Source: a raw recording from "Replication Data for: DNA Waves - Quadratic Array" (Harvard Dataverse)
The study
Cell-free polymer physics. Solutions of purified, stained DNA are driven by pressure through a square array of fixed micropillars and filmed by widefield fluorescence. DNA length, concentration, buffer and pressure vary between recordings. There are no cells or enzymes.

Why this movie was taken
It is one of a set at different pressures with the same solution, 5 kbp DNA at 422 ng/uL in 5x TE with beta-mercaptoethanol (inferred 3%). Here the nominal pressure is 300 mbar; when it was switched on or off is unknown. Grey is DNA-bound dye (YOYO-1 per the paper); brightness roughly follows local DNA amount and illumination. Pillars (the dark lattice, about 18 um pitch) and walls are dark. Single panel, 10x, mid-array (inferred from file name), about 1.60 um/pixel (inferred). 225 consecutive raw frames, 21.0 ms apart, 19 ms exposure, 27.62 to 32.33 s into a 60 s recording. Single molecules are not resolved, flow direction is not recorded, and fluid can pass several pillars between frames. Contrast is fixed within this movie (gamma 0.8) and not comparable with others. It was not selected for its content and may be uneventful.

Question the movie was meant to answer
At this DNA length, concentration and pressure, is the fluorescence between the pillars uniform and steady, or does it vary in space or time, and if so how?

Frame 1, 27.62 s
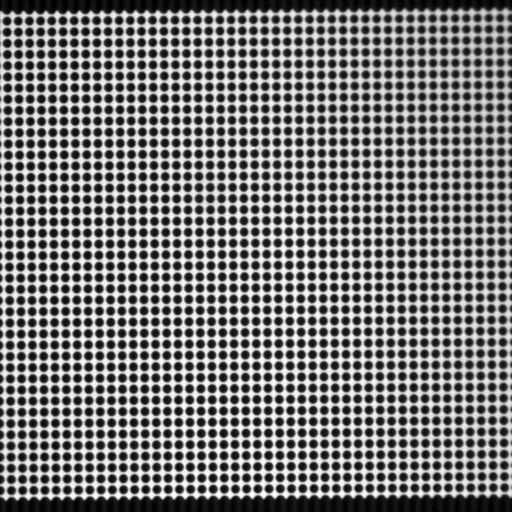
The system is a fairly concentrated, cell-free solution of short DNA being pushed through a square lattice of fixed pillars, and in this frame the DNA looks evenly spread. Each 5 kbp molecule is only about 1.7 µm long when stretched and coils to a few tenths of a micrometre, far smaller than the gaps between pillars. At 400 µg/mL in 5x TE, 48.5 kbp lambda DNA is about four times above the concentration where coils begin to overlap (PMC10893274). Shorter DNA overlaps less at the same mass, so by my scaling 422 ng/µL of 5 kbp DNA is only near overlap: neighbours probably touch but barely entangle. Flow stretches coils as they squeeze between pillars, and thermal motion recoils them. In other work, lambda DNA in square pillar arrays forms large, regular waves of concentration at high flow speed (PMC10893274). The test is whether these short, fast-relaxing chains do so at 300 mbar.

YOYO-1 fluorescence fills the interstices between pillars with no DNA-rich or DNA-poor bands, and the close-up repeats almost identically from one unit cell to the next. The narrowest gaps look dimmer than the four-pillar junctions, probably from optical blur rather than depletion. A smooth dimming and softening toward one side is more likely illumination or focus. One frame cannot show whether fluid is moving, nor exclude fluctuations over time.

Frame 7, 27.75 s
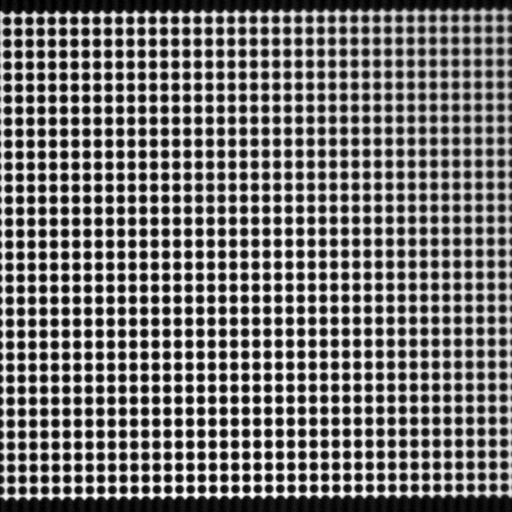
The DNA solution is flowing along the channel, yet it stayed evenly spread and steady over these 0.13 s. YOYO-1 fluorescence keeps the same level and the same repeating pattern around the pillars, with no band, wave or DNA-poor patch. Only a very faint unevenness, around a tenth of a percent, passes from gap to gap, and it reappears in the next frame displaced toward the brighter, sharper side of the array. The gradual dimming toward the other side stays put, which fits illumination or focus better than a DNA gradient carried by flow.

Short as it is, the interval is informative. I estimate that a stretched 5 kbp coil relaxes in several to a few tens of milliseconds, so the chains probably had time to stretch and recoil repeatedly without building a visible concentration pattern. Diffusion across one pillar spacing should take tens of seconds or more, so it could not have erased a large band between frames. Slower or rarer fluctuations remain possible.

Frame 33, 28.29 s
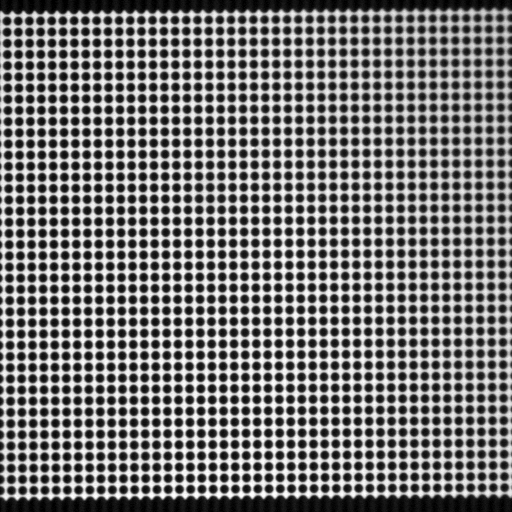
The DNA solution is still flowing, and still uniform and steady after another 0.54 s. YOYO-1 fluorescence keeps the same level in the spaces between pillars, with no band, wave or depleted patch forming or passing.

The longer wait strengthens the case. The faint unevenness carried by the fluid advances by anything from less than one to about six pillar spacings per frame, averaging between two and three, or a little over 2 mm/s. A spread that wide is expected where fluid at mid-depth outruns fluid near floor and roof. The array in view is roughly 45 pillars long, so most of the solution in view has been replaced at least once. Newly arriving DNA is as evenly spread as the DNA it displaced, and the side-to-side dimming, which stays fixed, is not a passing concentration gradient. The chains probably overlap too little, and store too little elastic stress, to gather into waves at this speed. This remains a guess, because stretching is not visible here.

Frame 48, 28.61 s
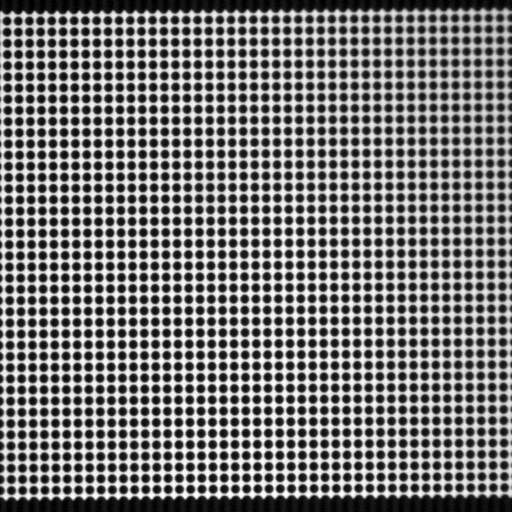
The DNA solution kept flowing and stayed uniform and steady for another 0.32 s. YOYO-1 fluorescence keeps its level and its unit-cell pattern right up to both side walls, with no band or DNA-poor patch growing or travelling.

About one second has now passed without a visible fluctuation, many of my estimated relaxation times for these chains. An instability paced by the relaxation of single chains should have had time to show itself, if it redistributes DNA enough to alter brightness. Its absence fits short coils that pass little stress to their neighbours. The faint unevenness still drifts along the channel in one direction, so there is net through-flow, but swirls that merely rearrange evenly mixed DNA would stay invisible. The evidence is for uniform concentration rather than for smooth streamlines. Brightness also shows no obvious bleaching, as expected if flow keeps renewing the dye-bound DNA.

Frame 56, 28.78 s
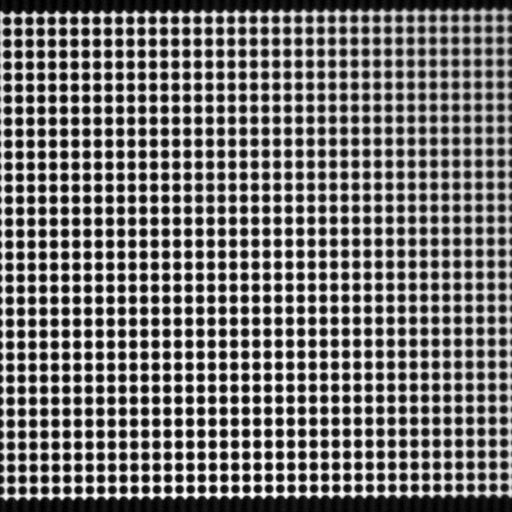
The DNA solution again stayed uniform and steady, now for a further 0.17 s. YOYO-1 fluorescence keeps the same level and the same pattern in each unit cell, and the area that changed most shows only slight flicker, with no band or DNA-poor patch that persists or travels.

This flatness is what a well-mixed solution of many small molecules should give. At 422 ng/µL I estimate about 75 molecules per cubic micrometre, so the space around each pillar probably holds tens of thousands or more, and random thermal variation in their number should stay below about one percent. Visible patches would therefore need the flow to gather the chains collectively, and nothing here suggests that it does. Weaker gathering, hidden within the flicker or averaged through the channel depth, remains possible.

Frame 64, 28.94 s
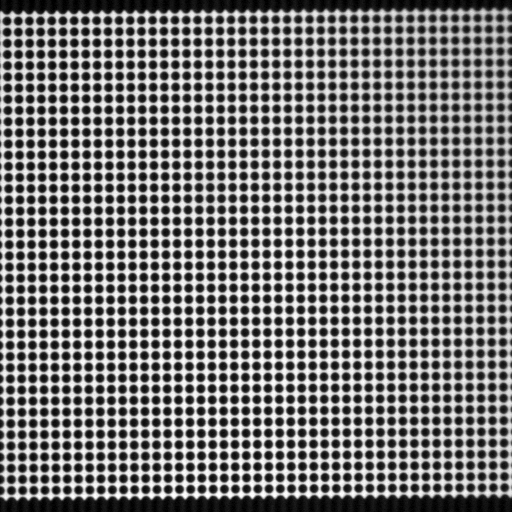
The DNA solution stayed uniform and steady for another 0.16 s. YOYO-1 fluorescence keeps its level and its pattern around the pillars, and the area that changed most, on the dimmer side of the array, shows no band or DNA-poor patch that grows or moves.

What this steadiness can exclude depends on the size of the fluctuation. Each exposure lasts 19 ms, and the faster fluid passes several pillars in that time, so a DNA-rich clump the size of one pillar gap would be smeared along the flow and could escape notice unless it rode a slow streamline. A band many pillars long, or a lane persisting along the flow, should survive the smearing, and neither appears. The evidence is therefore strongest against large-scale gathering of DNA. The stretched short chains probably carry too little stress to organise neighbouring gaps into such a pattern.

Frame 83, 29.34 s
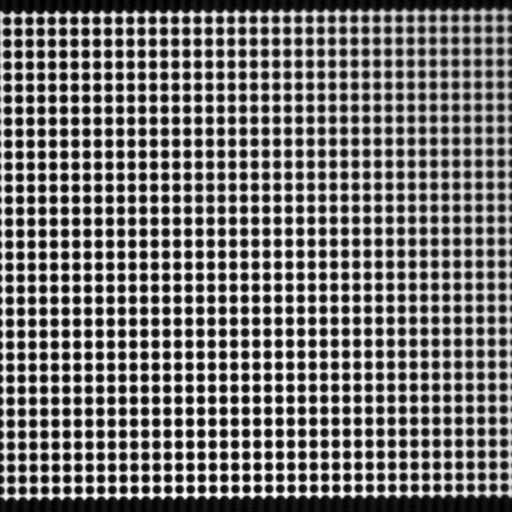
The DNA solution stayed uniform and steady for another 0.40 s, bringing the quiet stretch to about 1.7 s. YOYO-1 fluorescence holds its level and its pattern in every part of the array, and the area that changed most shows only flicker, with no band or DNA-poor patch that persists or travels.

The pillars also show no sign of collecting DNA. Chains that stuck to pillar surfaces or lodged in stagnant pockets beside them should gradually build bright rims or tails, yet the fluorescence around the pillars keeps the same shape. Any trapping is therefore too weak or too slow to see at this resolution. Coils this small probably slip around the pillars and escape hooking, whereas much longer DNA is known to drape over posts. A thin adsorbed layer already in place before this recording segment would not be distinguishable.

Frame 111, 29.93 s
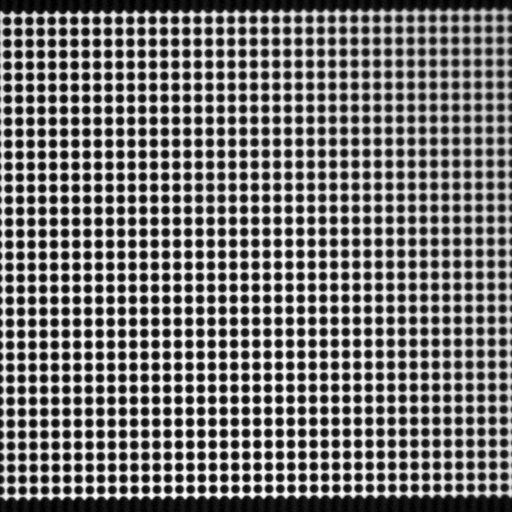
The DNA solution stayed uniform and steady for another 0.59 s, about 2.3 s in all. YOYO-1 fluorescence keeps its level and its pattern around the pillars, with no band or DNA-poor patch that persists or travels. The faint unevenness in the DNA keeps drifting toward the brighter side at two to three pillar spacings per frame, so flow is steady too. A slow wave repeating every second or two should by now have shown at least one cycle, so any larger-scale rhythm must be slower, rarer or too faint to see. This again fits short chains whose stretch does not build up across many pillars.

A tiny bright speck sits in a gap between two pillars, with a slightly dim patch just upstream of it, and it neither moves nor grows. Because fluid is streaming past, it must be lodged there. It may be a clump of DNA or dye, or simply dirt, and no bright tail trails from it downstream. It is therefore not evidence that the array is gathering DNA.

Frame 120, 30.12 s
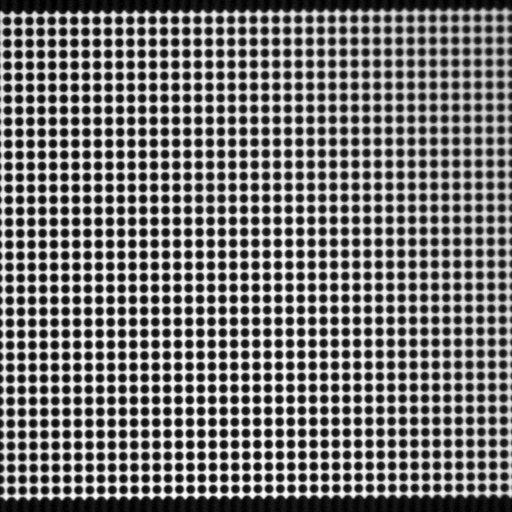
The flowing DNA carries its first visible passenger: at 29.97 s a tiny bright clump enters from the dimmer, upstream side and travels along one lane between pillar rows, about nine rows in from a side wall. It advances about 18 µm, one pillar spacing, per frame at first (roughly 0.8 mm/s), then slows to near 0.5 mm/s. It is probably an aggregate of DNA or dye riding a slow streamline near the floor or roof, since most of the fluid moves several times faster. Around it the solution stayed uniform and steady over this 0.19 s, about 2.5 s in all, and the clump draws no tail or band behind it.

The bulk flow bears on why. At two to three spacings per frame, fluid crosses one pillar spacing in about 8 ms, similar to or shorter than my guessed relaxation time, so some stretch could carry over from pillar to pillar. Uniformity may therefore mean that such short, barely entangled chains store too little elastic stress to gather DNA, even if they do not fully recoil. Stretch is not visible here, so this stays a guess.

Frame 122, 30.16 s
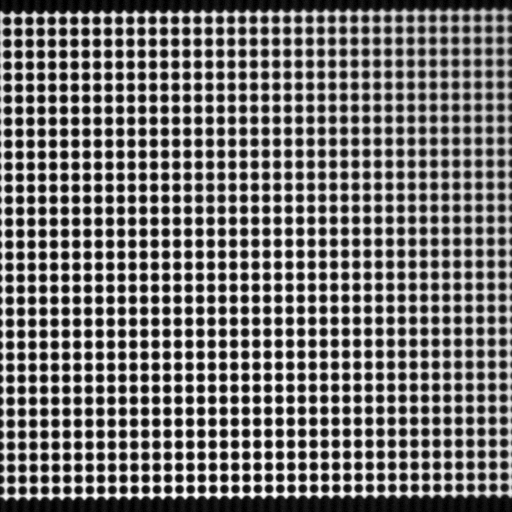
The DNA solution stayed uniform and steady over these 0.04 s while it kept flowing. YOYO-1 fluorescence keeps the same level and the same pattern around the pillars in three consecutive frames. The one thing that visibly moves is the bright clump, which advances about 20 µm downstream along its lane.

So short an interval says nothing new about slow changes, but it is a close check for fast-moving structure. At the bulk speed of two to three pillar spacings per frame, a broad DNA-rich band carried by the fluid would shift about five or six spacings here and still be in view, so it should appear as a stepwise displacement from frame to frame. None appears, which makes it less likely that the longer comparisons simply skipped over a strong travelling band. The chains are being carried through without being visibly gathered, although a very faint band could still be missed.

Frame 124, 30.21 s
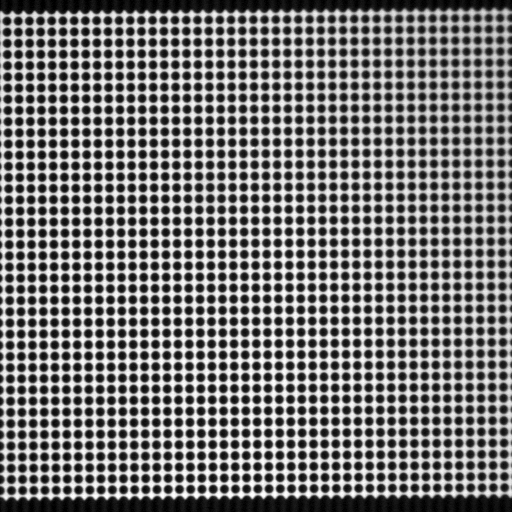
The DNA solution stayed uniform and steady over another 0.04 s. YOYO-1 fluorescence keeps its level and its pattern around the pillars, while the bright clump moves on about 24 µm downstream, a little over one pillar spacing. With the previous interval this makes about 0.08 s without a band being displaced from frame to frame. At the measured bulk speed a broad band would have moved about ten pillar spacings, yet none is seen. The clump moves through at its own slower pace and keeps its size, so it neither collects DNA as it goes nor falls apart.

Osmotic pressure may also help keep the DNA even. Gathering chains into a band means crowding coils that repel one another by charge and bulk, so elastic stress from stretching must outweigh that resistance. Short chains near their overlap concentration probably cannot sustain enough of it, although the stress itself is not visible here.

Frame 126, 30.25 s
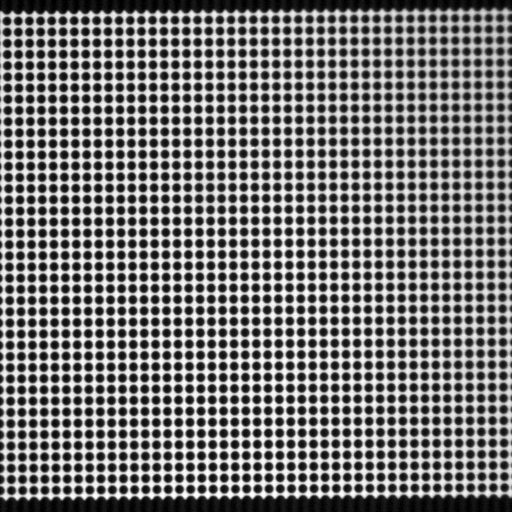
The DNA solution stayed uniform and steady over another 0.04 s. YOYO-1 fluorescence keeps its level and its pattern around the pillars in three consecutive frames, and only the bright clump changes place, moving about 24 µm further downstream in its lane.

With the two previous intervals, this makes about 0.13 s of closely followed frames without a moving band. Frame timing alone is unlikely to be hiding regular, broad waves: even if they advanced by exactly one wavelength per frame and so seemed to stand still, each frame would still show bands, and none does. Only waves short enough to blur out within one exposure, or too faint to rise above the flicker, could escape. The short chains are probably still not being gathered collectively. That a clump small enough to fit one gap can be followed, yet no band can, shows how even the surrounding DNA is.

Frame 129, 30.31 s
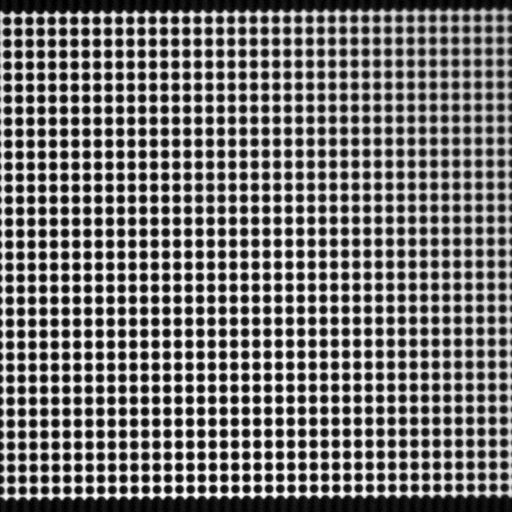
The DNA solution stayed uniform and steady for another 0.06 s, making about 0.19 s of closely followed frames without a moving band. YOYO-1 fluorescence keeps its level and its pattern around the pillars in four consecutive frames. The bright clump covers another 24 µm or so, still in the same lane.

The buffer refines my earlier point about repulsion between coils. I estimate that the ions in 5x TE screen DNA's charge beyond one to two nanometres, so chains probably repel only at close range. They should also be somewhat more compact and overlap less than in a low-salt buffer, leaving fewer contacts through which stretched chains could pull on one another. This may weaken the elastic stress and the resistance to crowding together, so screening alone does not predict an even solution. The frames show only the outcome: DNA flowing past the pillars without visible gathering.

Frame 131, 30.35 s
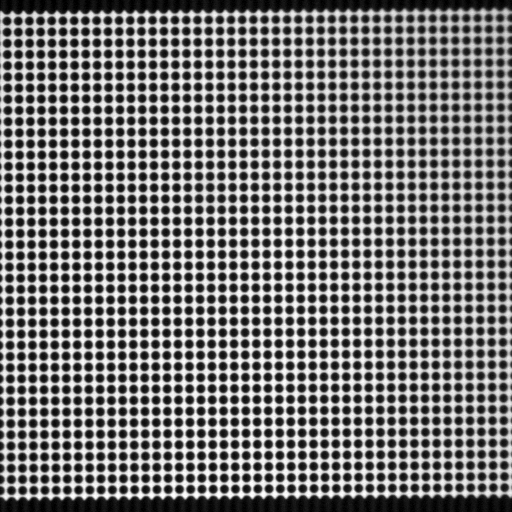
The DNA solution stayed uniform and steady over another 0.04 s, making about 0.23 s of closely followed frames without a moving band. YOYO-1 fluorescence keeps its level and its pattern around the pillars, while the bright clump advances by about one more pillar spacing.

Chain integrity also matters to the interpretation. In other work, light absorbed by YOYO-1 can bleach the dye and cut DNA through reactive oxygen, and beta-mercaptoethanol is added to limit both. Here it probably helps keep the chains near 5 kbp, so their weak tendency to gather would reflect their original length rather than damage. The frames cannot confirm this, because cut but still evenly spread DNA would look just as bright. Flow also helps: most of the DNA crosses the lit field in about a third of a second, so each chain receives little light there.

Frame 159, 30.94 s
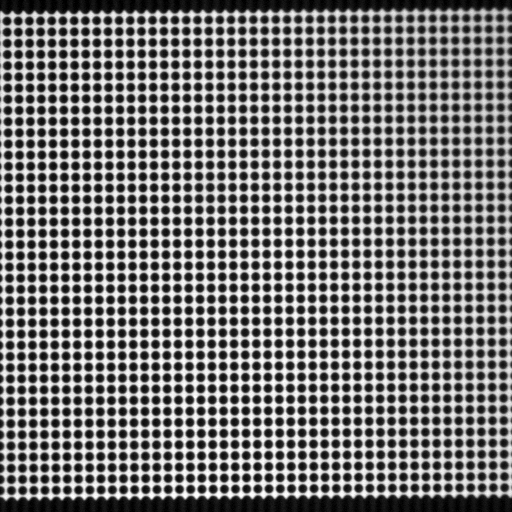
The DNA solution stayed uniform and steady for another 0.59 s, about 3.3 s in all. YOYO-1 fluorescence keeps its level and its pattern around the pillars, with no band or DNA-poor patch that grows or travels. The change toward mid-array is the bright clump, which travels about 280 µm down its lane, past some sixteen pillars, at a nearly constant 0.5 mm/s. It slips between the pillars without lodging and leaves no trail.

Location adds some weight to the uniformity. If the view is indeed mid-array, the flowing DNA has already passed many rows of pillars before reaching it, so a disturbance that strengthens from row to row would have had room to grow upstream and be carried into view. At the measured bulk speed, nearly ten view-lengths of solution have passed by now, none visibly banded. The short chains' elastic stress is therefore probably too weak to amplify small unevenness, rather than simply lacking distance to do so.

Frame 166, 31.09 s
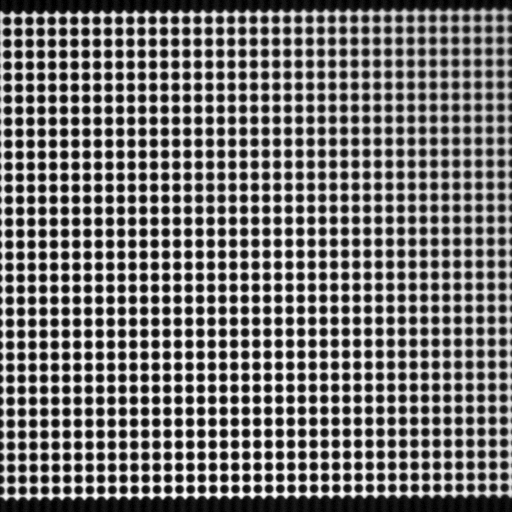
The DNA solution stayed uniform and steady for another 0.15 s, about 3.5 s in all. YOYO-1 fluorescence keeps its level and its pattern around the pillars, with no band or DNA-poor patch that grows or travels. The bright clump has now crossed onto the brighter side of the array, moving about 70 µm further along its lane.

The direction of flow settles one possible cause of the fixed dimming. Dye bleaching as DNA crosses the lit field should leave the downstream side dimmer, but here the dimmer side is upstream, where the fluid and the clump come from. The dimming is also strongest toward one corner, beside a side wall, whereas bleaching of fluid flowing parallel to the walls should dim the full channel width more evenly. Uneven illumination or focus is therefore likelier, and the gradient is no sign of uneven DNA.

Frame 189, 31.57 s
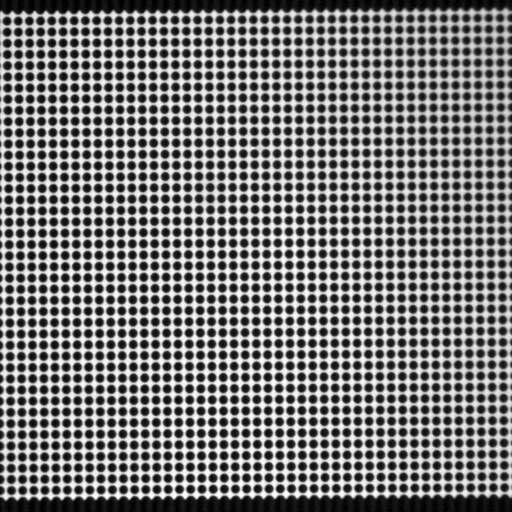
The bright clump leaves the view at the downstream edge at about 31.55 s, having crossed some 800 µm of array in 1.6 s at an average of 0.5 mm/s without changing lane, lodging or growing a tail. Behind and around it the DNA solution stayed uniform and steady for another 0.48 s, about 4 s in all, with YOYO-1 fluorescence keeping its level and its pattern around the pillars. The clump's passage is the likeliest reason for change on the brighter side here.

Chain length also suggests why the stress may stay low even if the coils do not fully recoil. I estimate that 5 kbp DNA has only about 17 stiff segments, so a coil can lengthen roughly fourfold before it is straight, against more than tenfold for 48 kbp lambda DNA. Near-rigid short chains probably add less elastic tension along curved paths around pillars. Stretch is not resolved here, so this remains a guess.

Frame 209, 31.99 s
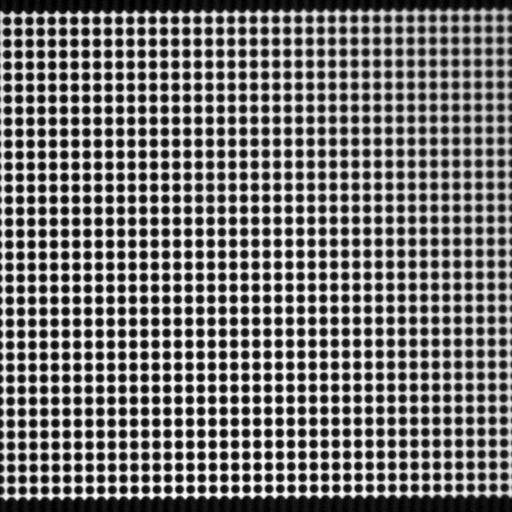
The DNA solution stayed uniform and steady for another 0.42 s, about 4.4 s in all. YOYO-1 fluorescence keeps its level and its pattern around the pillars, and with the clump gone the area that changed most, back on the dimmer side of the array, shows only flicker, with no band or DNA-poor patch that persists or travels.

The longer record bears on bleaching. The dye-bound DNA has kept its brightness to within about 0.1 percent since the start. Flow is a sufficient explanation, because the faint unevenness still drifts through at about three pillar spacings per frame, renewing most of the DNA in view every third of a second or so. Beta-mercaptoethanol probably slows bleaching as well, and the light dose is unknown, so the steady level does not tell how stable the dye itself is.

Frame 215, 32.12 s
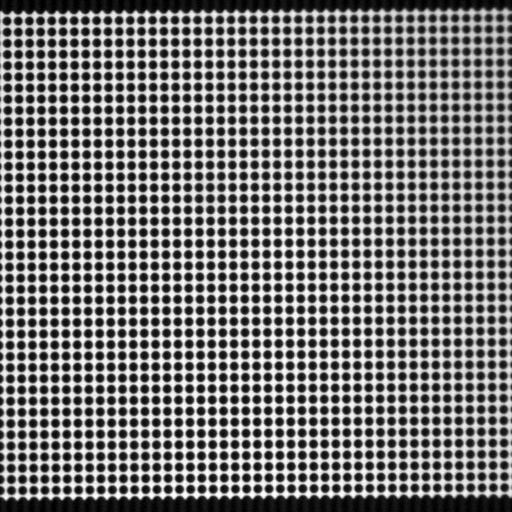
The DNA solution stayed uniform and steady for another 0.13 s, about 4.5 s in all. YOYO-1 fluorescence keeps its level and its pattern around the pillars in seven consecutive frames, and the area that changed most, on the dimmer side of the array, shows only flicker, with no displaced band or DNA-poor patch.

The side walls offer a separate check on the chains. In other work, flowing polymers can drift away from walls, leaving a DNA-poor layer, yet here fluorescence reaches the gaps next to both walls without a distinct depleted lane. Coils a few tenths of a micrometre across would probably leave only a layer of about that thickness, well below one pixel, so thin depletion at walls or pillars could still exist. What is absent is migration broad enough to empty whole gaps, although the fluid is streaming along those walls too, which fits short, weakly stressed chains.

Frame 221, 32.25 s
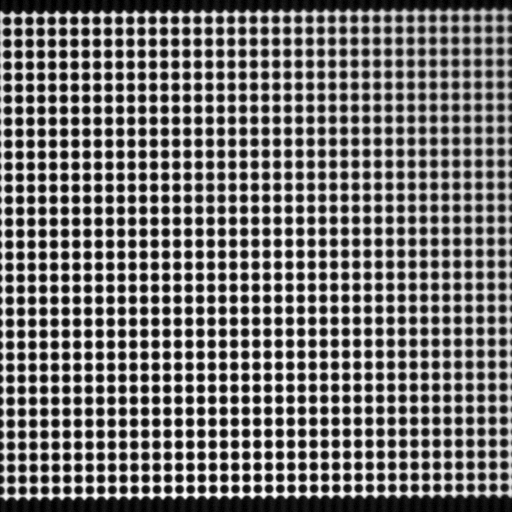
The DNA solution stayed uniform and steady for another 0.13 s, about 4.6 s in all. YOYO-1 fluorescence keeps its level and its pattern around the pillars in seven consecutive frames. The area that changed most, near mid-array, shows only flicker, with no band or DNA-poor patch that grows or travels.

Over this segment the answer is therefore uniform and steady, within what the flicker and resolution can reveal, and it holds for DNA that is moving at a little over 2 mm/s. Chain length, rather than total DNA mass, is probably decisive: in polymer solutions generally, the same mass divided into longer chains overlaps more and relaxes much more slowly, so it can store more elastic stress. Lambda DNA at 400 µg/mL relaxes in about 1.4 s (PMC10893274), against my guess of tens of milliseconds at most here. At 300 mbar these 5 kbp chains probably remain below the threshold for gathering into bands.

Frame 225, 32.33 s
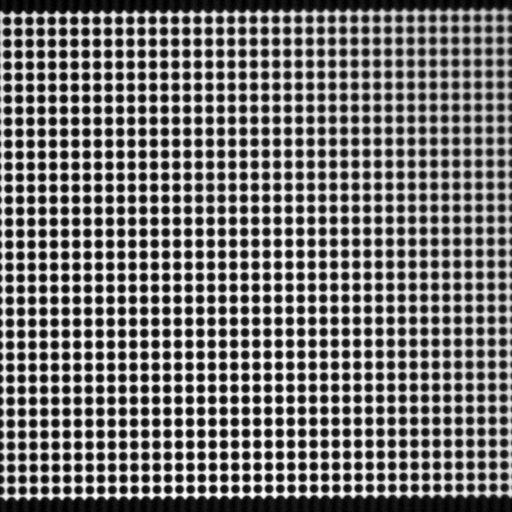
The DNA solution stayed uniform and steady for the final 0.08 s, completing about 4.7 s. YOYO-1 fluorescence keeps its level and its pattern around the pillars in five consecutive frames, and the area that changed most shows only flicker, with no band or DNA-poor patch.

The tiny bright speck noted earlier holds its place in its gap in all five frames. Because the solution around it is flowing, the speck must be anchored to a pillar or the channel surface, unlike the clump that travelled through, and the DNA passes it without building a visible tail downstream.

The segment therefore ends without visible gathering of DNA in a steadily moving solution. Weak elastic stress in these short, barely overlapping chains remains my preferred guess, and the higher pressures in the set would test whether a threshold exists.

